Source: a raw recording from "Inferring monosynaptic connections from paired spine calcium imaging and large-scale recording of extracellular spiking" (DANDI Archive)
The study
Embryonic Wistar rat cortical neurons are grown on high-density microelectrode arrays of 26,400 electrodes. Calcium in dendrites and spines is imaged while about 1,000 electrodes record spiking across the network. The authors ask whether the neuron driving a given spine can be identified by matching the spine's calcium signal to recorded spike trains.

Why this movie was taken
It is one of many paired recordings, not chosen for what it shows, and may be uneventful. It shows culture 2615 during spontaneous activity; no stimulus or drug is recorded. One grey panel shows the whole field, a single spinning-disk confocal plane. The calcium indicator is not named; cell bodies, dendrites and spines brighten when their calcium rises. Any faint regular grid is the chip's electrodes. Fifty units were sorted from the simultaneous electrode recording, not necessarily from cells in view. Imaging ran at 14.4 frames/s; raw frames 668-1387 of 1791 were averaged in fours, giving 180 frames about 0.28 s apart (0 to 49.6 s), so faster changes are blurred. Pixels are binned 2x2, which limits spine detail. Contrast is fixed (gamma 0.6); motion and bleaching are uncorrected. Scale is not recorded; the picture may be rotated or mirrored.

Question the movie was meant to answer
Does calcium fluorescence change during spontaneous activity, and if so where, when, and in which structures together or separately?

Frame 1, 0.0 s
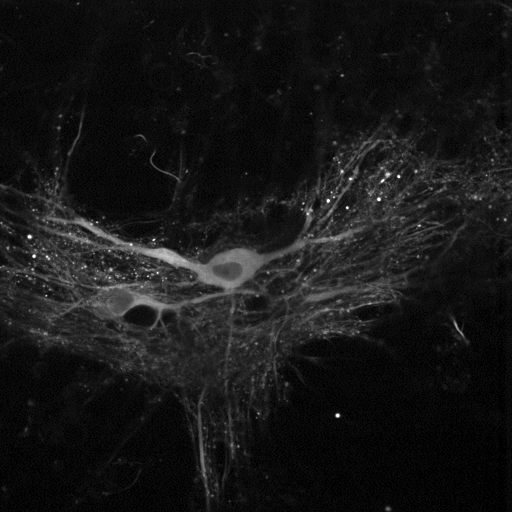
Two labelled cortical neurons lie within a thick fascicle of dendrites and axons, part of a dissociated network that has rewired itself on the electrode chip. The larger neuron sends stout, tapering processes, probably primary dendrites, out of opposite ends of its soma. Its smaller neighbour extends a thinner branching process around dark round gaps, probably unlabelled cell bodies. In such cultures, glutamate released onto spines opens NMDA receptors and raises calcium locally, whereas action potentials invading the dendrites open voltage-gated calcium channels and raise it throughout the cell. Recurrent excitation often gathers spikes into network bursts. The experiment asks whether local spine signals can be matched to the spike trains of particular presynaptic neurons.

For now, the large neuron's cytoplasm and proximal dendrites are evenly filled while its nucleus is darker, which suggests an indicator that is largely kept out of the nucleus and a cell with intact membrane. Brightness here combines calcium with indicator amount and cell thickness, so one frame cannot say whether either neuron is resting or firing. The bright puncta among the neurites could be spines, boutons, or indicator aggregates and debris; only those that flicker can be credited with calcium activity.

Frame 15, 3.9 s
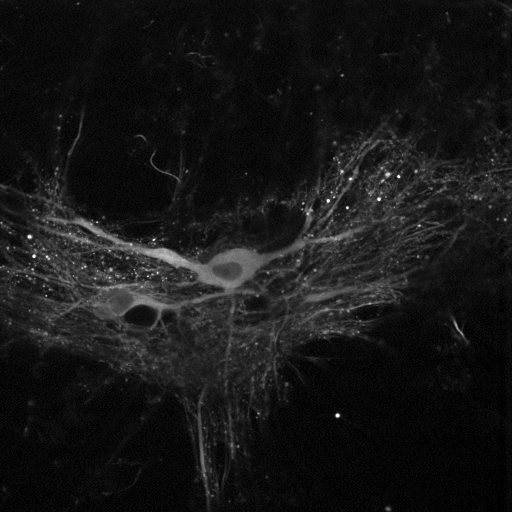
Neither labelled neuron fires a burst in these four seconds; both are finishing a recovery. The large neuron's soma and stout dendrite and the smaller neuron's cytoplasm dim by about a tenth, mostly in the first two seconds, while fine neurites around them hold level. Bleaching would dim all of them, so pumps and exchangers are probably clearing calcium left by activity just before this window. An elongated bright punctum in the fascicle beyond the opposite dendrite loses about half its local contrast over the same two seconds, which fits that reading.

One faint event interrupts the decline. At 1.1 s calcium rises by about 2 to 4% in the large neuron's soma and both its stout dendrites, with a few small spots beyond the opposite dendrite, while the smaller neuron keeps fading. The electrodes record only a small firing peak then, so the large cell probably fired a spike or two without recruiting its neighbour. Most other bright round puncta stay fixed and steady, which favours aggregates or debris but does not rule out quiet synapses.

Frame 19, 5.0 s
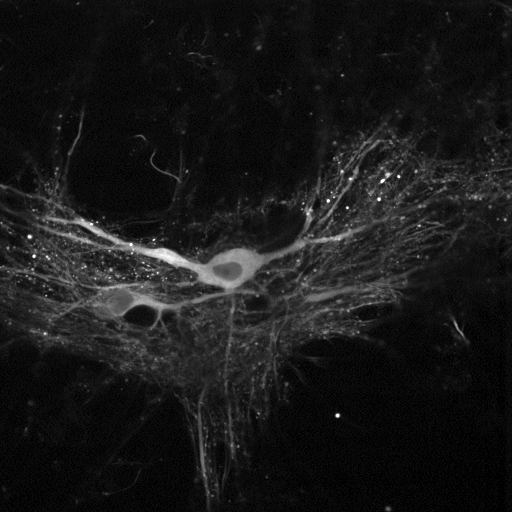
The network fires what is most likely a population burst, ending the quiet period: between 3.9 and 4.2 s, calcium rises in both neurons, their dendrites and the surrounding neurites. No direction of spread is resolved, as expected if spikes invade the arbors within milliseconds and open voltage-gated calcium channels. The isolated bright spot outside the fascicle stays constant, which argues against a change in illumination.

Recovery differs by compartment. The fine neurites are brightest at 4.2 s and have largely dimmed by 4.7 s, whereas the large neuron's stout dendrite falls more slowly and its soma is still raised at 5.0 s. Thin processes have more membrane per volume, so pumps and exchangers probably clear them faster.

A few puncta on or beside that dendrite, inconspicuous before the burst, stay bright as the shaft dims. They may be spines with prolonged NMDA-receptor calcium entry, though boutons of crossing axons are possible. These puncta, at least, are active rather than debris.

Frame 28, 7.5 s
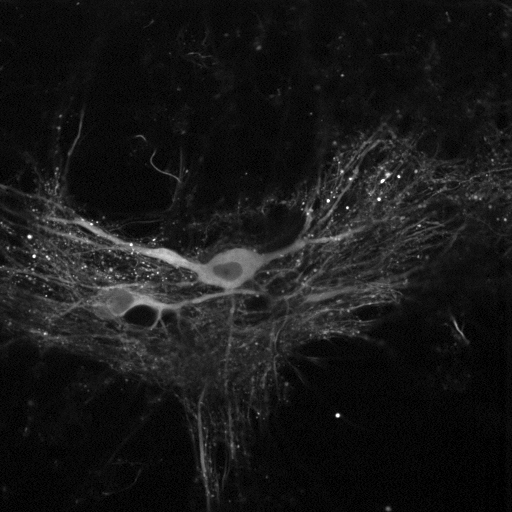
A second, weaker network event follows the burst, and this time the two neurons respond unequally. The large neuron's soma and stout dendrite first dim for about two seconds, interrupted at 6.1 s by a small rise of about 4 to 6% that also lifts its opposite dendrite and some other neurites but not the smaller neuron. The large cell and part of the network probably fired briefly then. At 7.2 s calcium jumps by about 70% in the smaller neuron's cytoplasm and thin process, together with many neurites. The large neuron joins in, but less: its soma and dendrites gain about 25 to 40%. Its soma reaches about a sixth of its strong-burst rise and the smaller cell up to a third, so the smaller cell probably fired more spikes.

The puncta along the large neuron's dendrite, which had been fading since the first transient, brighten at 7.2 s as strongly as after a full burst and are still bright at 7.5 s, when the smaller neuron is already dimming. Their full signal beside a weakly responding shaft fits synaptic NMDA-receptor entry into spines, but boutons of active crossing axons would look similar. Showing which requires matching their timing to the recorded spikes.

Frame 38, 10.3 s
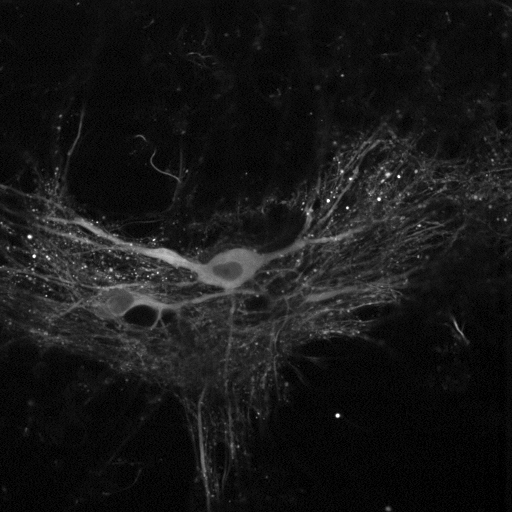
The network falls quiet again and calcium is cleared, with no burst through 10.3 s. The smaller neuron's cytoplasm and thin process lose most of their extra brightness within about a second, then fade only slightly. The large neuron's soma and stout dendrite, which had risen less, return to their earlier decline in about half a second. This is what pumps and exchangers would produce once spiking stops. At 9.1 and 9.7 s a few small spots beyond the opposite dendrite lift faintly, near the limit of detection, with little change in the cells.

The puncta along the large neuron's dendrite recover at different rates. One loses most of its extra signal by about 8.0 s, whereas the brightest fades over about 1.4 s, outlasting the shaft beside it. That supports small, separately regulated compartments, either spines or boutons. In the fascicle beyond the opposite dendrite, a very bright elongated punctum also fades, while close neighbours stay bright. That contrast separates a probably active synaptic structure from likely aggregates or debris, and argues against bleaching or a focus shift as the main cause of its dimming.

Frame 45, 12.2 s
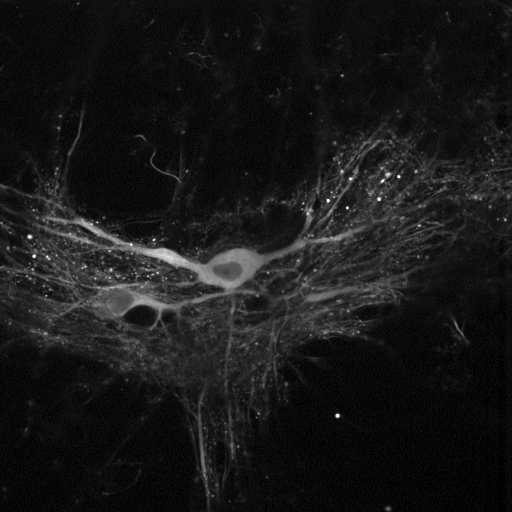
The network fires another burst, and this time it strongly recruits both neurons. Calcium rises by 10.5 s and climbs further by 10.8 s in both cells' cytoplasm, their dendrites and neurites across the fascicle, while the isolated spot stays constant. No direction of spread is resolved. The large neuron, which joined the 7.2 s event only weakly, now brightens along both stout dendrites and in its soma, whose signal more than doubles. This fits spike trains opening voltage-gated calcium channels throughout the arbor, probably helped by synaptic entry. The two-step rise may reflect continued spiking, but slow indicator binding or averaging across the onset could also produce it.

Clearance is already rapid by 11.1 s, especially in fine neurites, and most of the extra signal is gone by 12.2 s. The large neuron's dendrite again recovers more slowly. A few puncta along it remain visible at 11.1 to 11.6 s as the shaft dims, but the cell-wide rise at the peak hides any separate synaptic contribution.

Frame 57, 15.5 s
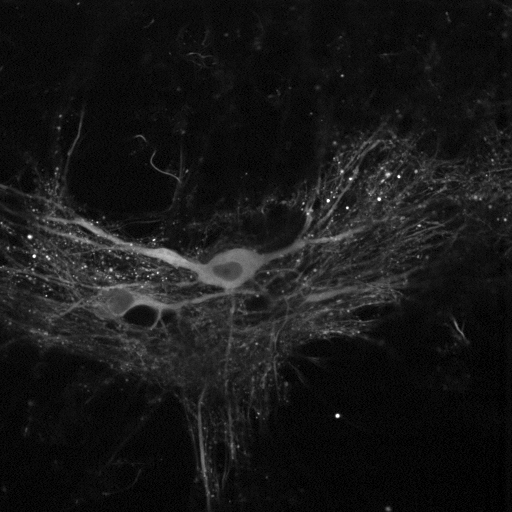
The network fires no burst for more than three seconds, and the neurons finish clearing calcium from the 10.5 s burst. The large neuron's soma and stout dendrites dim gradually, with most of the visible loss before about 14 s. The smaller neuron and fine neurites, which had largely recovered by 12.2 s, change little. The earlier events came about three seconds apart, but none follows on that schedule, so the bursts are not strictly periodic. Synaptic depression, slow potassium currents or the wait for a chance trigger could each explain that.

The quiet is not complete. At 13.6 to 13.9 s two neighbouring beads on a thin process at the fascicle's edge brighten two- to threefold, then fade over about 1.4 s, while the tissue around them hardly changes. Two beads rising together suggest boutons of one firing axon, though spines remain possible. At 14.1 s calcium rises about 3% in the large neuron's soma and both stout dendrites, but not in the smaller neuron, beside a small peak of recorded firing. In the fascicle beyond the opposite dendrite, the elongated bright punctum dims while round neighbours hold steady, suggesting local clearance in a spine or bouton.

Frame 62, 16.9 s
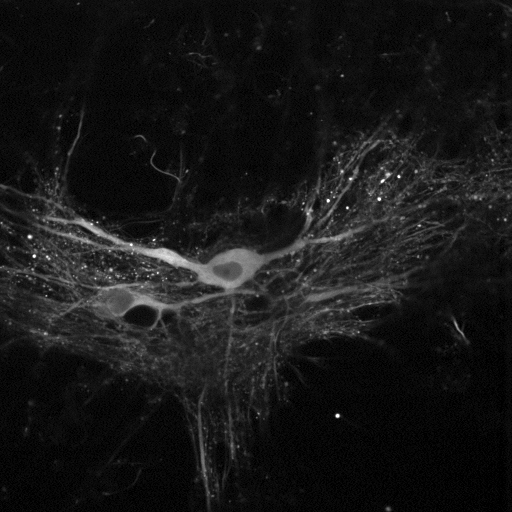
The network fires another population burst about five seconds after the last, again recruiting both neurons. Between 15.5 and 15.8 s calcium rises in their cytoplasm, their dendrites and neurites across the fascicle, while the isolated spot stays constant. The rise peaks within one averaged frame, so neither origin nor direction can be resolved. The large neuron's soma brightens less than its stout dendrite, probably because its volume dilutes calcium entering through the membrane.

Clearance is well under way by 16.1 s. Fine neurites and the smaller neuron's process lose most of their extra signal by 16.3 s, whereas the large neuron's dendrite remains slightly raised at 16.9 s.

At least one punctum on that dendrite, inconspicuous before the burst, stands out from 16.1 s and is still bright at 16.9 s as the shaft dims. Such persistence fits prolonged NMDA-receptor entry or slow clearance in a spine, but a crossing bouton remains possible.

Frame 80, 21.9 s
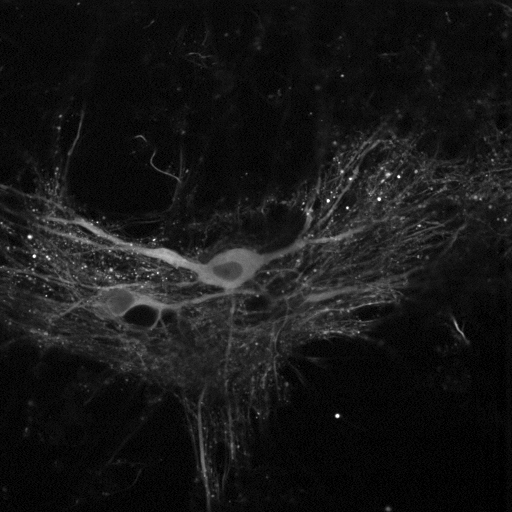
The network fires no burst for about six seconds after 15.8 s, and the large neuron finishes clearing calcium. Its stout dendrite dims most between 16.9 and about 18.6 s, then levels off. Its soma falls less, and the smaller neuron and fine neurites, already mostly recovered, barely change. A decline that slows as it nears baseline fits pumps and exchangers removing calcium, whereas steady bleaching alone would not favour the recently active dendrite.

One clearly local event breaks the quiet. At 18.8 s two small spots in the fascicle beyond the large soma, one beside a stout neurite, brighten together and fade over about a second, while both neurons and the neighbouring shaft stay level. The larger response matches or exceeds the same spot's rise in bursts. Spots lying apart that fire together suggest boutons along one axon, but input from one cell to separate spines is possible.

The punctum on the large neuron's dendrite, still bright at 16.9 s, is inconspicuous by about 18.6 s, as expected of an active spine or bouton. The elongated punctum beyond the opposite dendrite dims again while its round neighbours hold steady, which strengthens the case for a synaptic structure tied to bursts.

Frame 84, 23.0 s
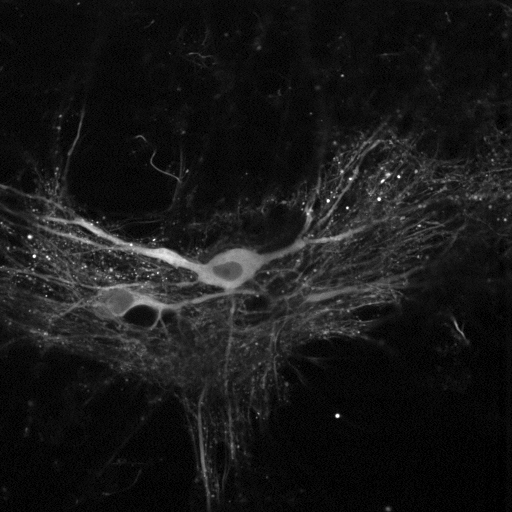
The network fires another population burst about 6.4 seconds after the last, and again strongly recruits both neurons. Between 21.9 and 22.2 s calcium rises in their cytoplasm, dendrites and neurites across the fascicle, with no resolvable origin, while the isolated spot stays constant. Counting only the strong bursts, successive intervals have been about 6.4, 5.3 and 6.4 seconds, so the pace is irregular rather than slowing; the weaker 7.2 s event fell inside the first interval.

Clearance repeats the earlier order. Fine neurites and the smaller neuron's process lose most of their extra signal by 22.4 to 22.7 s, whereas the large neuron's stout dendrite is still raised at 23.0 s.

A punctum on that dendrite emerges from the dimming shaft at 22.4 s and persists through 23.0 s. In the fascicle beyond the opposite dendrite, the elongated punctum that had faded is bright again, supporting burst-linked calcium in a spine or bouton.

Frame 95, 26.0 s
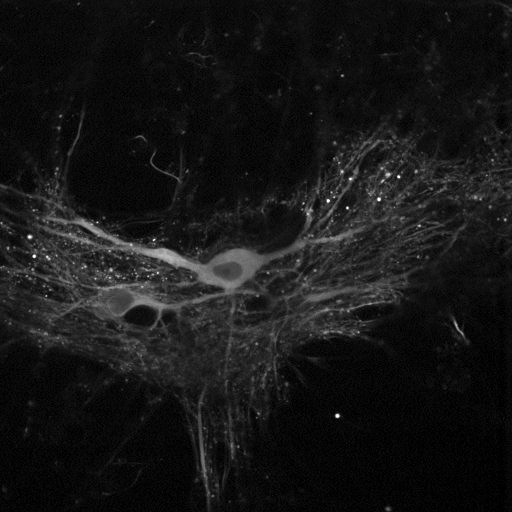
The network is silent again for at least three seconds, and the large neuron finishes clearing the calcium left by the 22.2 s burst. Its stout dendrite loses most of its remaining extra signal by about 24.4 s and then fades slowly. Its soma declines less, while the smaller neuron and fine neurites, already near baseline, barely change. The same slow tail after each strong burst fits pumps and exchangers working through a thick compartment's larger store of bound calcium, though bleaching may contribute to the shallow end.

The punctum on that dendrite is weaker by 23.6 to 24.1 s but remains faintly visible, so part of its brightness may be resting indicator. Puncta between the two neurons look slightly crisper at 24.4 s without any rise in the shafts, too small a change to call synaptic activity. In the fascicle beyond the opposite dendrite, the burst-linked puncta dim again while close neighbours hold steady, repeating their earlier behaviour as probable spines or boutons.

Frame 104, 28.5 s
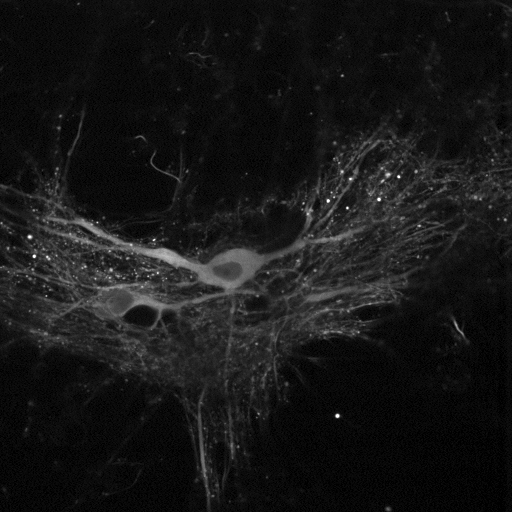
The network stays silent through 28.5 s, about 6.3 seconds after the last burst and nearly as long as the longest interval so far. Both neurons now sit close to a resting plateau: their cytoplasm, dendrites and the surrounding neurites hold almost the same brightness throughout, with at most a slight shared fade. The large neuron's stout dendrite no longer shows the distinct decline seen after the burst, so most of the calcium that entered then has probably been cleared. Bleaching could account for the small loss that remains.

The fine processes running out of the fascicle, and the puncta along them, show no change larger than the variation between neighbouring moments. No punctum between the two neurons brightens and persists while the shafts stay quiet, so this interval offers no convincing isolated synaptic event. Single spikes or weak spine inputs could still have escaped detection.

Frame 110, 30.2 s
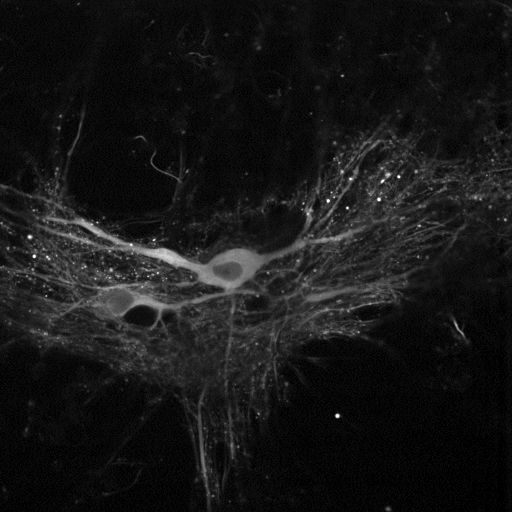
The network fires another population burst about 6.6 seconds after the last, ending the resting plateau. Between 28.5 and 28.8 s calcium rises steeply in both neurons, their dendrites and neurites across the fascicle, while the isolated spot stays constant. All compartments rise within one averaged frame, so no origin can be assigned. This interval almost matches the previous 6.4 seconds; recovery may have settled near this pace, though chance remains possible.

Fine neurites and the smaller neuron's process lose most of their extra signal by 29.4 s, whereas the large neuron's stout dendrite is still slightly raised at 30.2 s. Its nucleus stays darker than the cytoplasm but brightens by about 70% and falls more slowly, taking about 0.8 s to lose half its rise against 0.4 s in the soma. Cytoplasmic glow would fade with the cytoplasm, so calcium is probably entering the nucleus, where some indicator must be present; in hippocampal neurons calcium crosses the nuclear envelope freely (PMC1950097).

As that shaft dims, one punctum stands out by 29.4 s and persists to 30.2 s; others farther along fade sooner. Unequal decay suggests separate spines or boutons clearing calcium at their own rates.

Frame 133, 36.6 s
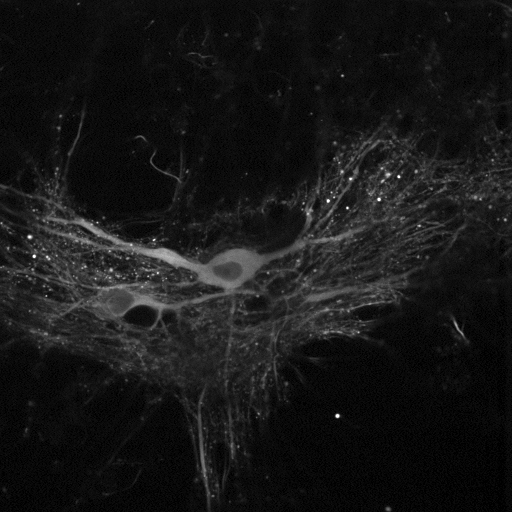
The network fires no burst through 36.6 s, about 7.8 seconds after the last and the longest gap so far, so recovery has not settled near a 6.5-second pace. The large neuron clears most of its remaining calcium before about 32.4 s, then fades only slowly; the smaller neuron and fine neurites, already near baseline, change little. Pumps and exchangers would produce the early decline, and bleaching may explain some of the later fade.

At 32.4 s calcium rises by about 3% throughout the large neuron's soma and both stout dendrites for roughly one averaged frame, while the smaller neuron stays level. No network firing peak was recorded then, so this cell probably fired a spike or two on its own. About a second later a few small spots in the fascicle beyond the opposite dendrite lift without a matching rise in the large neuron, possibly synaptic activity on one axon or dendrite.

The punctum that outlasted the burst on the large neuron's dendrite weakens by about 31.3 s. Beyond the opposite dendrite, the burst-linked elongated punctum dims again while close neighbours stay bright, as expected of a spine or bouton now without input.

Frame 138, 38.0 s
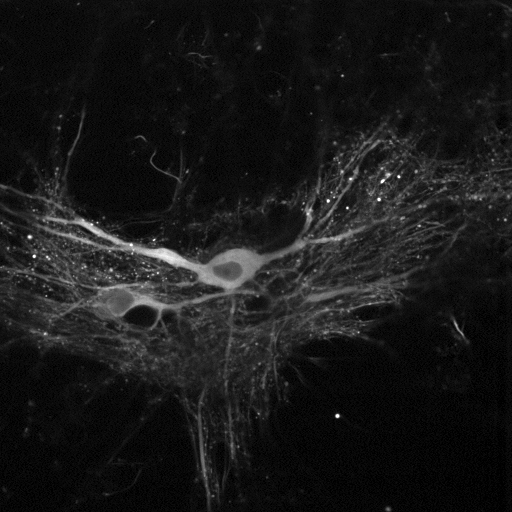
The network fires another population burst, ending the longest gap so far, about 8.4 seconds, so intervals have lengthened overall but unevenly. Calcium is raised by 37.1 s in both neurons, their dendrites and neurites across the fascicle, then climbs much further by 37.4 s, while the isolated spot stays constant. As at 10.5 s, the two-step rise could reflect continued spiking, slow indicator binding or averaging across the onset, and it reveals no origin.

Fine neurites and the smaller neuron lose most of their extra signal by 38.0 s, whereas the large neuron's stout dendrite and soma remain raised.

One punctum on that dendrite is already bright at 37.1 s, is masked by the shaft at the peak, and stands out again at 37.7 to 38.0 s. Its early appearance fits synaptic entry beginning with the burst, though a crossing bouton would look similar. In the fascicle beyond the opposite dendrite, burst-linked puncta have brightened again while several neighbours hold steady.

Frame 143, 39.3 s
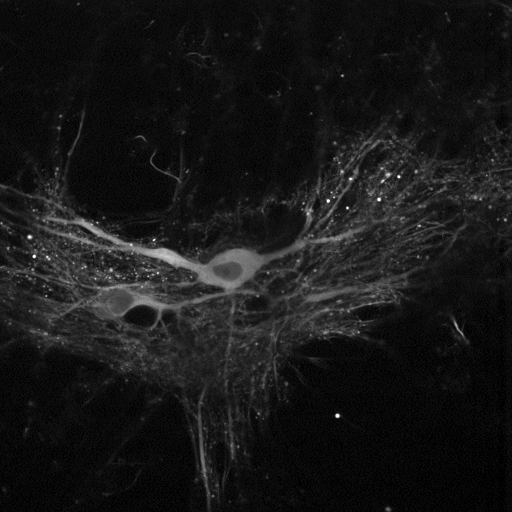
The network falls quiet after the 37.4 s burst, and the large neuron clears the calcium left in its thick compartments, with no new event by 39.3 s. Its stout dendrite dims steadily, fastest before about 38.8 s. The narrower stretch farther from the soma loses its extra brightness sooner than the swollen base. This gradient within one dendrite supports the idea that pumps and exchangers clear thin segments faster, though calcium entry may also have differed along it. The soma falls more gently, and the smaller neuron, already mostly recovered, fades only slightly.

The punctum on that dendrite stays distinct through 38.5 s, then weakens by 39.3 s, so its calcium again outlasts the peak by one to two seconds. In the fascicle beyond the opposite dendrite, the burst-linked puncta dim while close neighbours hold steady. Puncta between the two neurons look crisper from about 38.8 s, but a slight focus shift or the dimmer surrounding neurites could explain this without new synaptic input.

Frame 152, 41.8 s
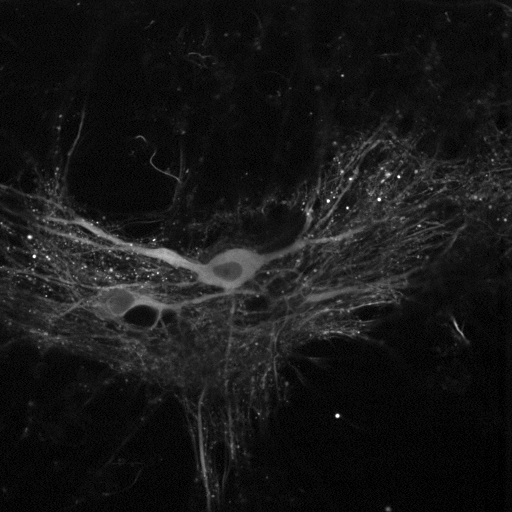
The network stays silent through 41.8 s, about 4.4 seconds after the last burst, and the large neuron completes the slow end of its calcium clearance. Its stout dendrite and, less so, its soma dim slightly, mostly before about 40.5 s, then nearly level off. The smaller neuron, its thin process and the fine neurites barely change. This flattening fits pumps and exchangers bringing the thick compartments close to resting calcium, with bleaching perhaps contributing to the small remaining fade.

The puncta between the two neurons stay sharp and almost equally bright throughout, without flickering or brightening separately from the shafts. Their steadiness supports the view that their crisper appearance near 38.8 s did not signal new synaptic input; they are probably aggregates, debris or quiet synaptic structures. A few small puncta beside the large neuron's dendrite also remain visible at rest, so visibility alone does not show activity. Single spikes or weak spine inputs could still be missed.

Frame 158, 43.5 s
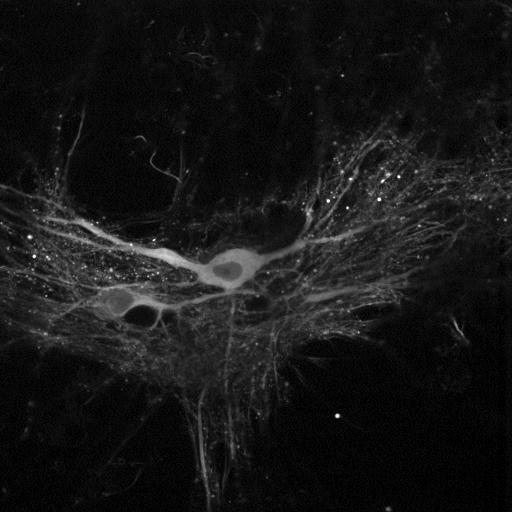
The network fires another strong population burst only about five seconds after the last began, so the lengthening of intervals does not continue. Recovery from the previous burst may set a minimum wait, with chance fluctuations in excitation deciding when the next begins. Between 41.8 and 42.1 s calcium rises in both neurons, their dendrites and neurites across the fascicle, while the isolated spot stays constant; no origin is resolved. The steep rise after this short wait suggests that enough excitability had recovered to recruit both cells again.

Fine neurites and the smaller neuron's process lose most of their extra signal by 42.7 s, whereas the large neuron's stout dendrite, especially its swollen base, is still slightly raised at 43.5 s. The same punctum emerges on that dendrite by 42.4 to 42.7 s and weakens by 43.5 s, with smaller ones visible farther out. Its repeated, slow decay fits a burst-driven spine, though a crossing bouton remains possible.

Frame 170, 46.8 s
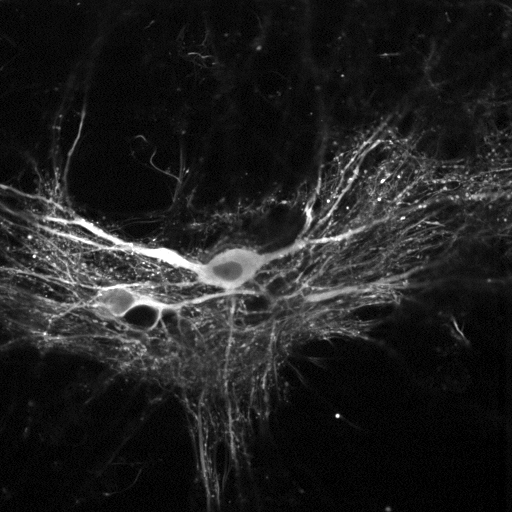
The network fires another population burst after about four seconds of quiet. Beforehand, the large neuron's stout dendrite finishes dimming by roughly 45 s, and both cells stay near baseline through 46.3 s. By 46.8 s calcium has risen steeply in both neurons, their dendrites and the fascicle's neurites, most likely through spike-driven voltage-gated channel opening. The dendrite again brightens more than the soma. The interval, about 4.7 seconds, is close to the previous one, so the pace has shortened from its 8.4-second maximum.

Recruitment is broad but not universal: a straight neurite leaving the fascicle brightens to more than twice its resting level, whereas the nearby hooked process hardly changes. It may belong to a cell that did not fire, or be unhealthy.

The bright puncta divide into two groups. The elongated one beyond the opposite dendrite brightens with the burst, more than doubling in local contrast as it has each time, as an active spine or bouton would. The round ones only look duller because the neurites around them brighten; they stand out about 5% less at the peak, as in earlier bursts, and are probably aggregates or debris.

